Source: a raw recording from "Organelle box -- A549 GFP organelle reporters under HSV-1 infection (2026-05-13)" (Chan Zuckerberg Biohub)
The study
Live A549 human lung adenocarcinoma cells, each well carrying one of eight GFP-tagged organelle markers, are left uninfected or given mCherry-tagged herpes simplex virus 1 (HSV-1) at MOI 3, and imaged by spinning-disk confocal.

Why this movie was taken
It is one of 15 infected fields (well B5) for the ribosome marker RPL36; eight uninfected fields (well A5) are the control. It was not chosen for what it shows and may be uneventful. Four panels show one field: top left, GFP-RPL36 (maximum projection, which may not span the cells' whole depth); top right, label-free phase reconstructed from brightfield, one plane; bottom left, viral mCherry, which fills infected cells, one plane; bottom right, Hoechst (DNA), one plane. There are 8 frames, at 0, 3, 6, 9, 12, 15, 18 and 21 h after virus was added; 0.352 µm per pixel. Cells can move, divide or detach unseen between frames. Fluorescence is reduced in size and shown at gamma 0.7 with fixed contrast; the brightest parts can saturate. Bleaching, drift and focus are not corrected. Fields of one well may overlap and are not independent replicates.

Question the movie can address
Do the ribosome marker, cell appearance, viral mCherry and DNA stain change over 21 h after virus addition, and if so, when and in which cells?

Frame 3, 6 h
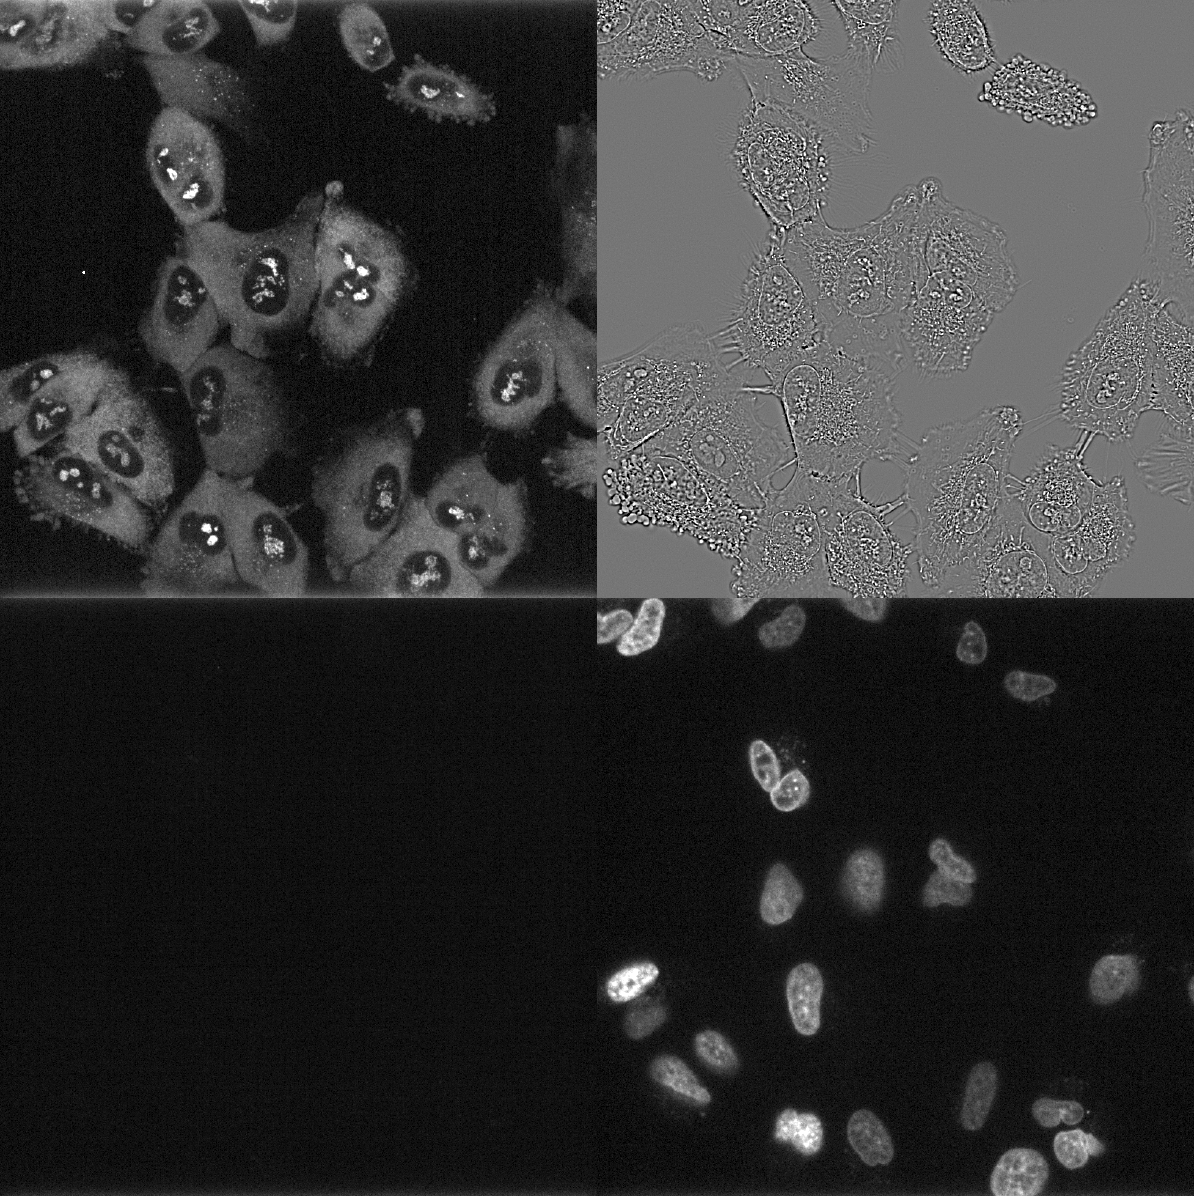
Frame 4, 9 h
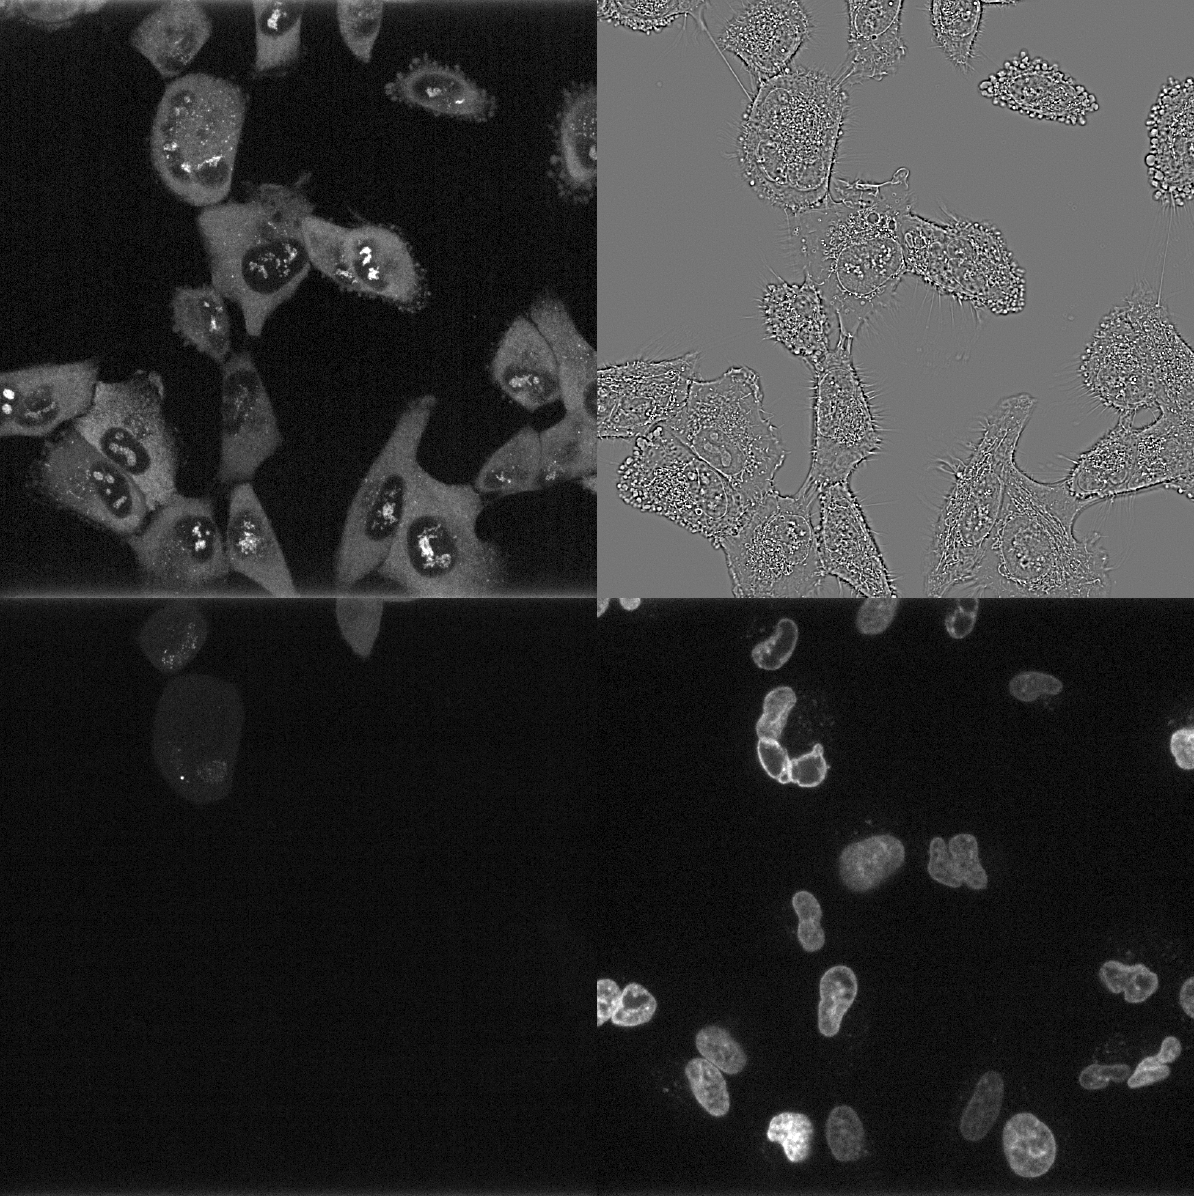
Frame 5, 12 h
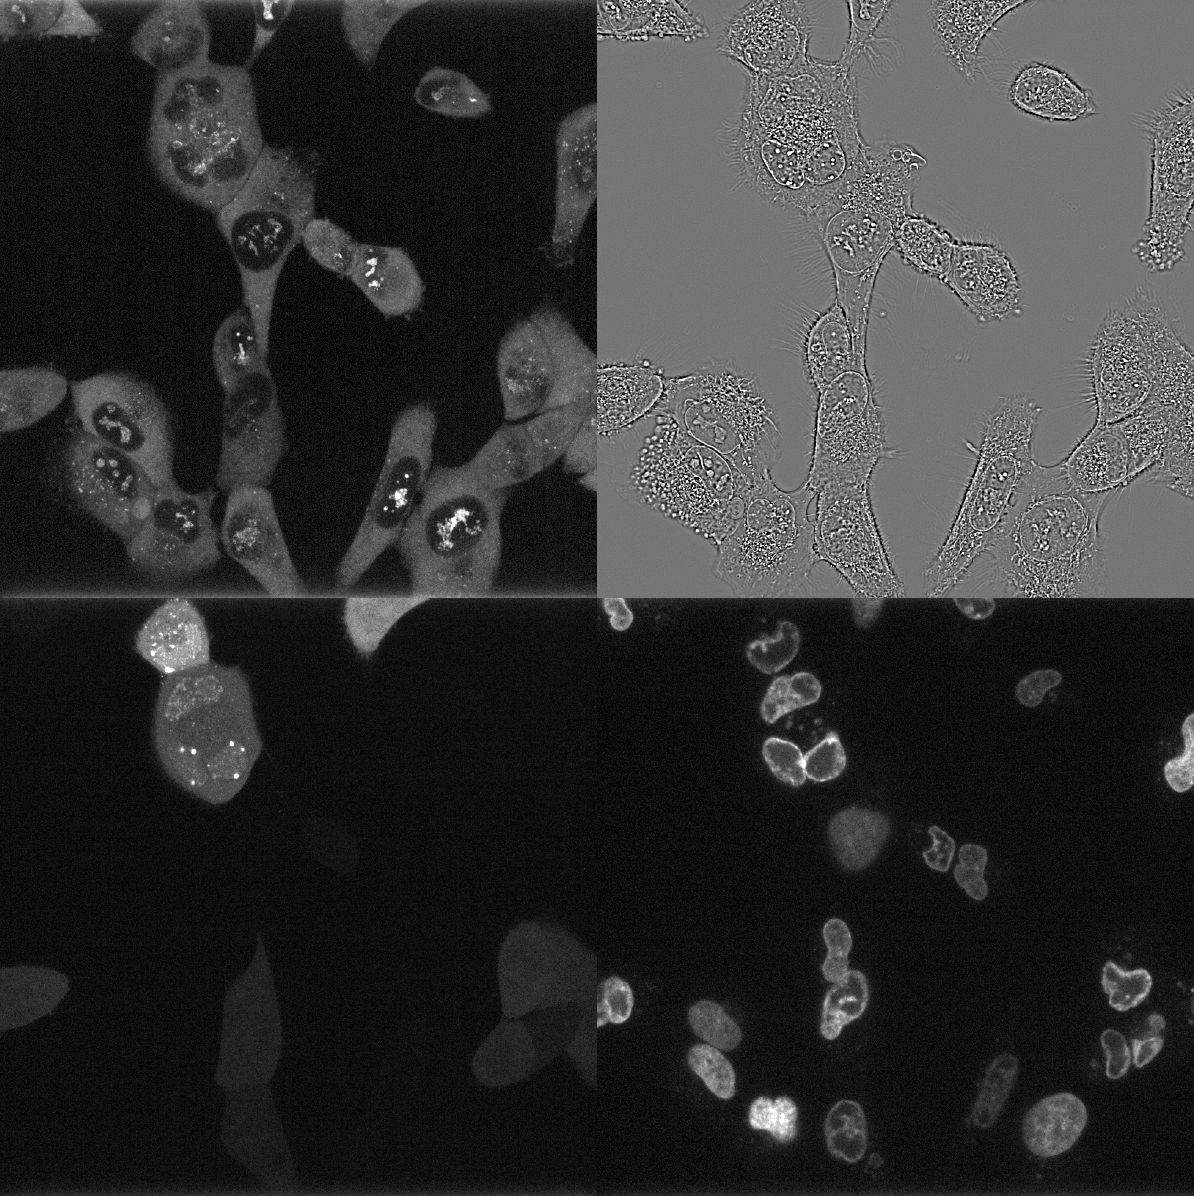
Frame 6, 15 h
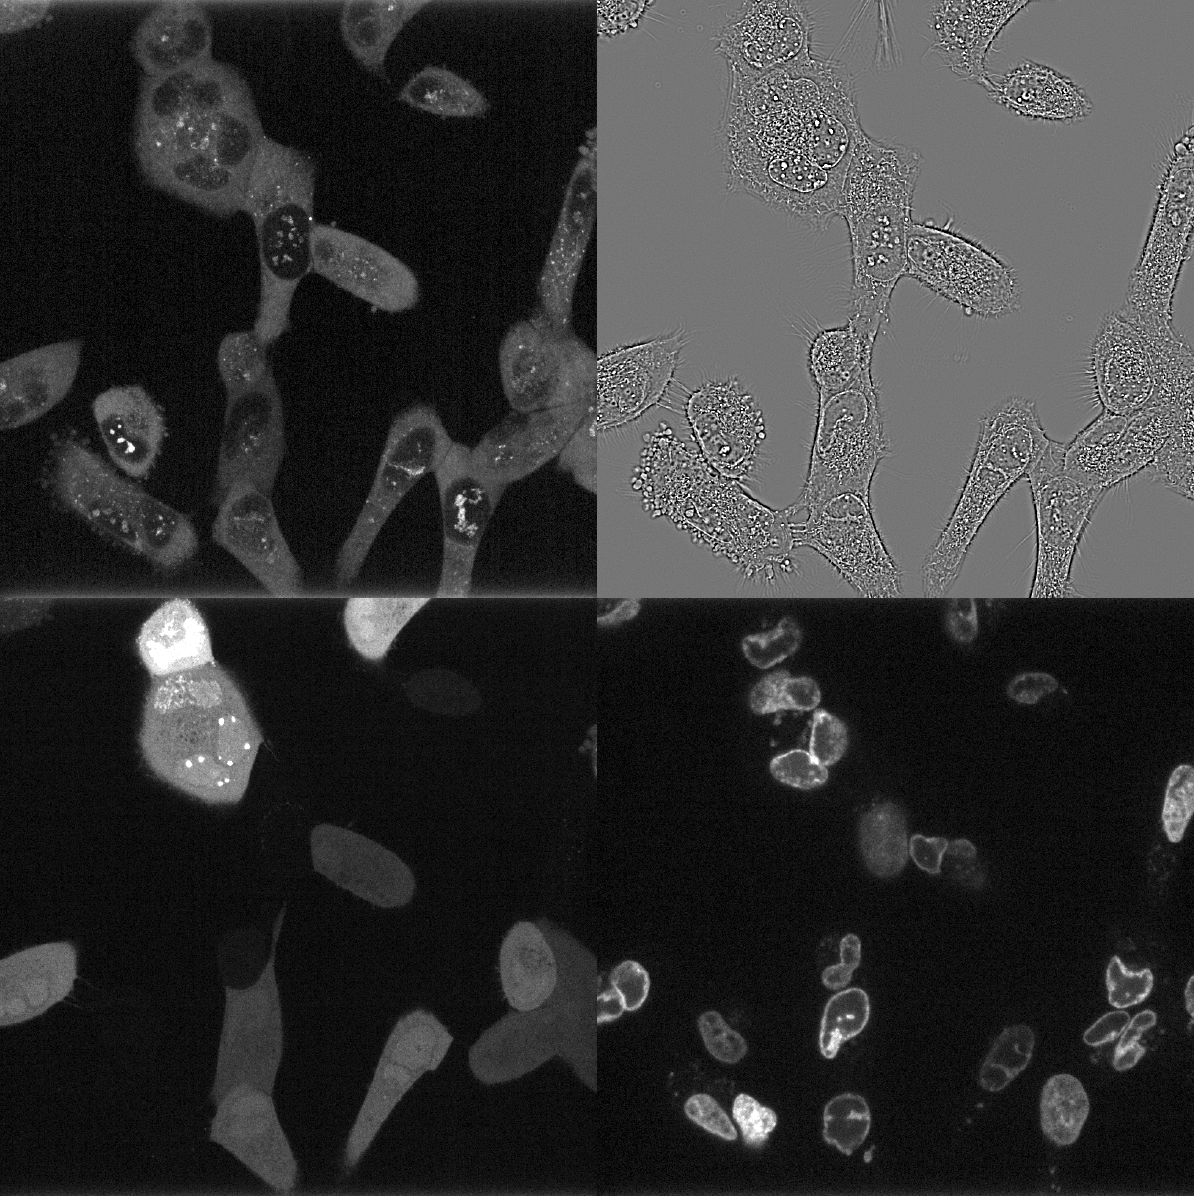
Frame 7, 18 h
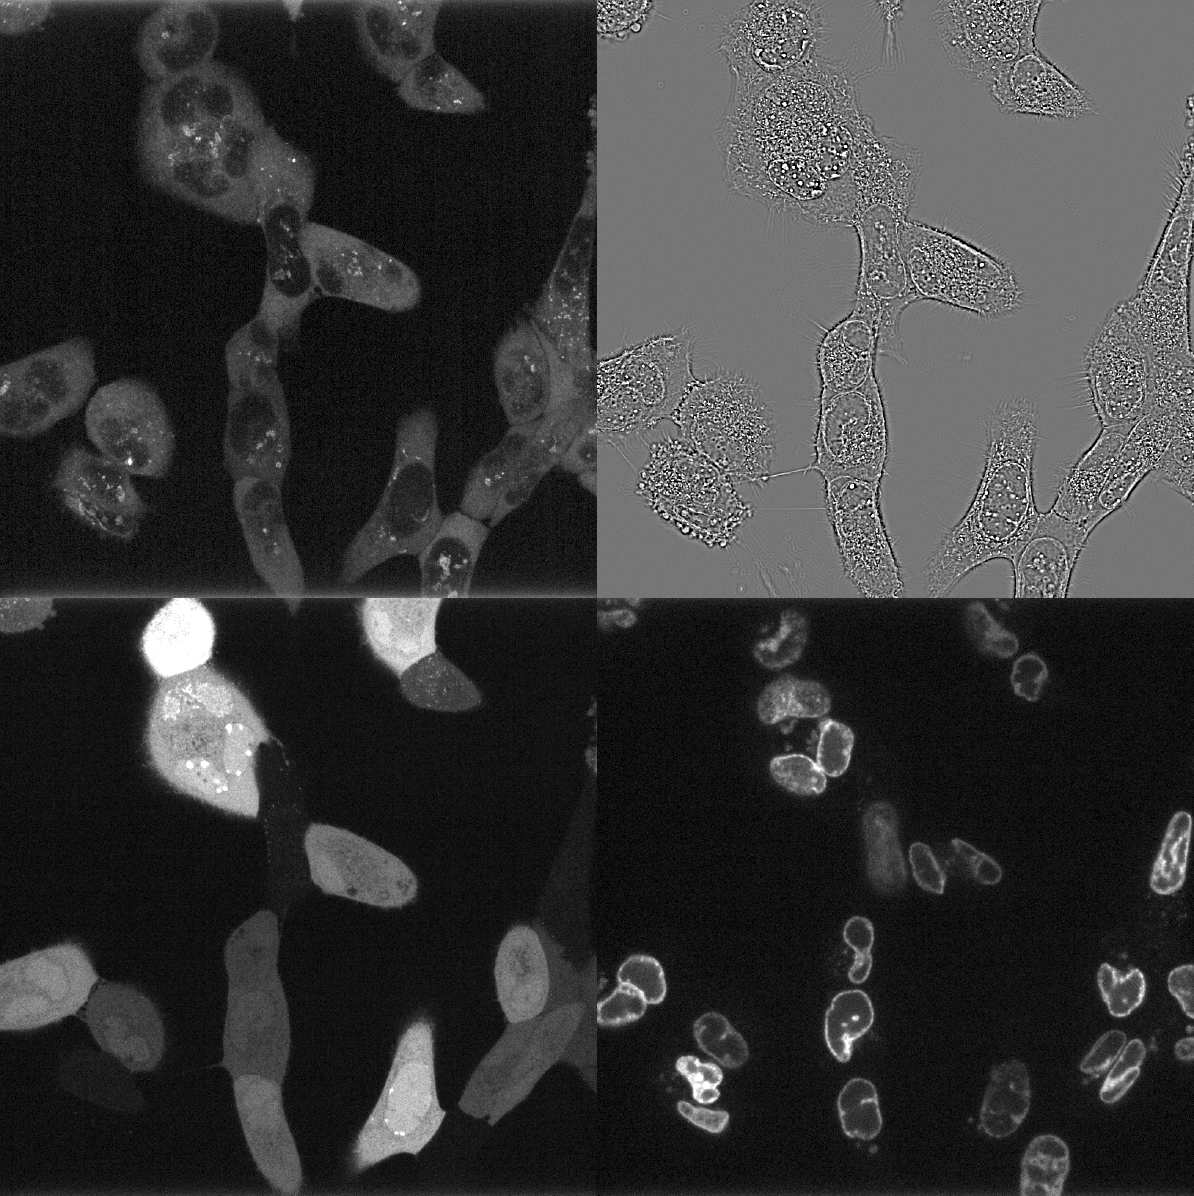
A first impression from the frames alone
Chromatin moves to the nuclear rim or partitions before the viral reporter is clear, sometimes with nucleoli still bright. Seen: bright Hoechst rims and cleared interiors appear one frame before clear mCherry in several cells. The binucleate cell at 6 h and the lower-right cell at 18 h still have bright nucleoli. Known: HSV-1 replication compartments push host chromatin outward. Inference: DNA pattern is an earlier label-independent sign of infection than this reporter, and chromatin rearrangement can precede nucleolar loss. Reporter maturation delay explains part of the lead.

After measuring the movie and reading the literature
Infected nuclei hollow as faint viral signal appears
In herpes-infected lung cells the DNA moves to the edge of the nucleus, usually within the same three-hour step in which the viral red signal first becomes measurable; a clear head start is seen against bright red signal, but against measurable signal only in a minority of cells.

First, what cannot be tested: there is no early viral marker, no Hoechst z stack, and 3 h sampling. The cause (replication compartments) and any lead shorter than 3 h are therefore inference.

HSV-1 replicates in the nucleus and its compartments are known to push host chromatin to the envelope. That pattern is clear here. In the main field, nuclei with rim-to-core Hoechst above 1.5 rise from 0% at 0-3 h to 80% at 21 h. It repeats in 4 of 4 infected fields, all from one well; two uninfected fields stay flat, with 1 of 361 nuclei above 1.8.

Is it earlier than the reporter? Before CLEAR mCherry, yes: all five named cells, and 23-24 tracks chromatin-first against 2-8 mCherry-first at a high cut-off. Before DETECTABLE mCherry, only the left-edge and central cells qualify (2 of 5). The binucleate and right-hand cells are slightly above background (z 6.4 and 4.2) and the lower-right one clearly so (22.9).

In pooled tracks with a sensitive mCherry cut-off, both events fall in the same frame in 21-27 of 40-42. The remaining order depends on the chromatin cut-off: 2 chromatin-first against 13 mCherry-first with a score trained on bright cells, 6 against 10 with one trained on faint cells, 13 against 6 when that is loosened. No general order can be claimed.

A minority lead is supported but fragile. Among infected nuclei without detectable mCherry, 24 of 155 are called changed against 18 of 361 uninfected (p 0.00016), and 10 of 13 tracked ones turn positive next frame against 24 of 70 (p 0.006). At a stricter cut-off these fall to 11/155 against 9/361 and 3/4 against 31/79 (p 0.30). The tests were post hoc and each condition is one well.

Nucleoli: of 64 nuclei newly called changed, 17% keep bright RPL36 nucleoli, against 3% of 165 established ones and 73% of uninfected nuclei. So chromatin can change first, but dim nucleoli without rims also occur.

Could processing produce it? Hoechst and mCherry are single planes, so focus can create mild rims but not large holes confined to infected wells. Fixed display contrast hides faint mCherry and inflates the apparent lead. The GFP maximum projection and cell rounding limit the nucleolar ordering.

Nearest print: PMC6832731 (opened) reports marginalisation concurrent with compartment growth and nucleolar sparing; PMC8673650 quantifies it. What is left is the timing against this reporter in A549, unresolved.

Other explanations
1. General lead of chromatin over detectable reporter. For: 13 vs 6 tracks at the loosest chromatin cut-off. Against: 2 vs 13, 6 vs 11 and 6 vs 10 at stricter ones. About 0.1.
2. No lead at all; threshold only. For: bright-trained score calls just 4/155 mCherry-undetectable nuclei. Against: early-trained score 24/155 vs 18/361, and rim ratio in these nuclei at 9 h above uninfected (AUC 0.73, from 0.42 at 0-3 h). About 0.35.
3. Focus, rounding or well difference makes mild rims. Multilobed uninfected nuclei show rims, Hoechst is a single plane, and each condition is one well. Cannot explain ratios >2; could explain part of the mild pre-reporter shift. Contributing about 0.3.
4. Glare from bright neighbours makes mCherry look early. Dropping mCherry-first tracks near bright signal leaves 9 of 11 and 8 of 10, so at most partial.
5. Hoechst bleaching, toxicity or saturation. Uninfected wells stay flat; saturated Hoechst pixels <=0.6% at 0 h and <=0.1% later. Below 0.02.

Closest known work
PMC6832731 (opened) is the nearest: live Hoechst time-lapse in EYFP-ICP4 HSV-1 Vero cells at 10 min intervals; compartments enlarge from about 4 hpi and chromatin moves to the periphery, called concurrent; enlarged compartments 'covered most of the nucleus but excluded the nucleolus'. Same: live Hoechst marginalisation, nucleolus spared at first. Differs: Vero/B cells, immediate-early reporter. Captions of Figure 1A and Movie S1 suggest they show the phenotype. Left as new: only its timing against this particular diffuse reporter in A549, which is unresolved here.
PMC8673650 (opened): spinning-disk Hoechst in HSV-1 VP26-mCherry Vero cells at 4, 8, 12 hpi; marginalisation quantified, no onset ordering seen.
PMC7948757 (opened): dual-reporter timestamp virus; early and late reporters mark different stages.
PMC6570482 (opened): single-cell variation in ICP4 onset.
PMC13757682 (opened): review of marginalisation and nucleolar disassembly.
Abstracts only: PMC5378911, PMC5473834, PMC3019417.

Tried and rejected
My first draft said mCherry-undetectable infected nuclei are rearranged no more often than controls and that the lead is mainly a display effect; that rested on a classifier trained on bright, late cells, and the early-trained test went against it, so both statements are withdrawn.
Other results that did not favour a lead: rim >1.5 as predictor 4/5 vs 37/90, p 0.16; rim >1.8 never seen in tracked mCherry-negative nuclei; non-nucleolar void fraction 3/24/14; void AUC 0.41 at 9 h; early score predicting next-frame mCherry AUC 0.64 (p 0.07) at 6 h and 0.62 (p 0.15) at 9 h.
Results that did favour it: rim ratio at 6 h predicting 9 h, AUC 0.76, p 0.003, though faint mCherry itself gives 0.70, p 0.026, and the rim fails at 9 h (0.54); loose rim >1.3 gives 11 chromatin first vs 8, but it calls 12.7% of controls.
First segmentation script failed, fixed. Tracks are automatic nearest neighbours over 3 h; the 14-track montage of discordant cases was looked at, others not curated. Missing tests: finer time sampling, early viral marker, z stacks; cannot be run here. Four uninfected fields not opened.

